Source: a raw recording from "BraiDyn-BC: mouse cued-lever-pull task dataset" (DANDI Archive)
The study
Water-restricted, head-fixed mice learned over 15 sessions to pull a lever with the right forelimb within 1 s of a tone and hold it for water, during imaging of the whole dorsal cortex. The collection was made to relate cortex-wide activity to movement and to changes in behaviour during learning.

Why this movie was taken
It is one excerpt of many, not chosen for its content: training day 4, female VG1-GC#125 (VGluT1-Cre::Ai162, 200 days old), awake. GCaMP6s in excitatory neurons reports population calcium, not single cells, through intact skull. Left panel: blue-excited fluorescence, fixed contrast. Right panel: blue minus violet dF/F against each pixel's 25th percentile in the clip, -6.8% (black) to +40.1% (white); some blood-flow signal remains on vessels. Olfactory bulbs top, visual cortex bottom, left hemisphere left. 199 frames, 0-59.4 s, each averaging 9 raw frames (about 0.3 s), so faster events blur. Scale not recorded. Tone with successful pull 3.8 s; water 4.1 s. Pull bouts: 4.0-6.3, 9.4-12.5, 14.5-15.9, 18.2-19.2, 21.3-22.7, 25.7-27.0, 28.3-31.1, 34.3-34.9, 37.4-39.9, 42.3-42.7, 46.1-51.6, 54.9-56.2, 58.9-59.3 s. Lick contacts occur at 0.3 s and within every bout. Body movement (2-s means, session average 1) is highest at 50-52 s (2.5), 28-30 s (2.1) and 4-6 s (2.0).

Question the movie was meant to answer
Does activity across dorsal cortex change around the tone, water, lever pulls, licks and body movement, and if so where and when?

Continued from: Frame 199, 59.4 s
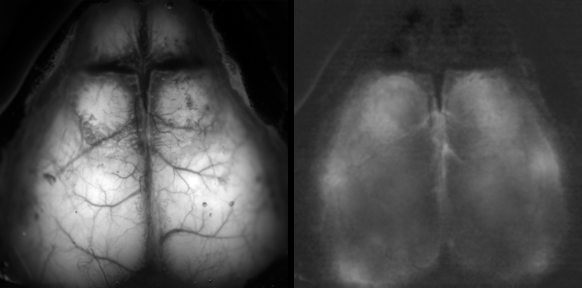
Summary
Excitatory populations across the dorsal cortex repeatedly ran a loose, mostly bilateral sequence around pulls. Frontal motor and lateral somatosensory cortex fired together near pull onset (3.9, 9.3, 18.3, 25.5 s), often before the lever moved (21.0, 36.9, 42.0, 45.6, 54.6 s). One such burst came with no pull, lick or tone and little body movement (53.1 s). The drive usually collapsed within about a second, frontal cortex quieting medially first. Paired central somatosensory foci, probably limb or trunk territory, then stood out (5.4, 10.2, 27.0, 38.4 s) and persisted through strong movement (48.9-51.6 s), fitting sensory feedback. Posterior visual cortex often joined late.

Broad dips followed (8.4, 33.0, 57.0 s), through reduced firing, delayed blood absorption or both. Retrosplenial cortex was sometimes active in pauses (17.7, 20.7, 45.3 s). The sequence varied: brief pulls could lack sharp foci (19.2 s), the long bout contained a second cycle (47.4 s), and foci also appeared between pulls (27.9 s). The last burst (58.8 s) was still fading when the clip ended.

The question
Partly. Activity changes clearly around pulls: frontal and lateral cortex before or at onset, then central somatosensory cortex (10.2, 26.7, 56.1 s). The central foci track body movement best (r about 0.7 across 2-s means, against 0.2-0.3 for frontal cortex). Cortex rises around the tone (3.6-3.9 s), but similar bursts occur without one, and the pull follows within 0.2 s. Water arrives during that pull, so neither effect is separable. During pulling, lateral frontal activity averages about 15% with lick contacts and 3% without, while the central foci average about 12% either way; twice, frontal activity started with late licks rather than the pull (28.8, 47.4 s). Licks usually begin with the pull, so this is suggestive. One animal, 0.3-s averages and residual blood signal limit timing, and learning cannot be judged.

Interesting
1. Bursts can precede lever movement, with probable barrel cortex sometimes leading (18.0, 54.3, 58.5 s). The lead is fairly certain; its cause is not. A resting clip of the same mouse shows about 20 similar frontal bursts in a minute, nearly all without lever or lick contact, so a pull command is not required. Arousal, whisking or spontaneous activity could drive them. Their size, symmetry and frontal spread also resemble abnormal discharges reported in some GCaMP6 lines (PMC5604087), and two other mice of this genotype had smaller frontal peaks. Electrical recording, face video and unaveraged frames would help.

2. The olfactory bulbs follow their own course: low during many bursts (25.5, 54.6 s), often bright afterwards (43.5, 46.5 s), with a lag of about 0.6 to 2 s. Sniffing could drive them. I am confident of the dissociation, less of the cause, since blood or motion may contribute to the dips. Recording respiration, controlling odours and blocking the nostrils would test it.

3. Retrosplenial cortex can be active while somatosensory cortex is suppressed (17.7, 20.7 s), perhaps marking a pause between movements. Confidence is low to moderate, because it was absent before some pulls. Analysing many pauses with full haemodynamic correction, then silencing retrosplenial cortex, would test whether it affects the next pull.

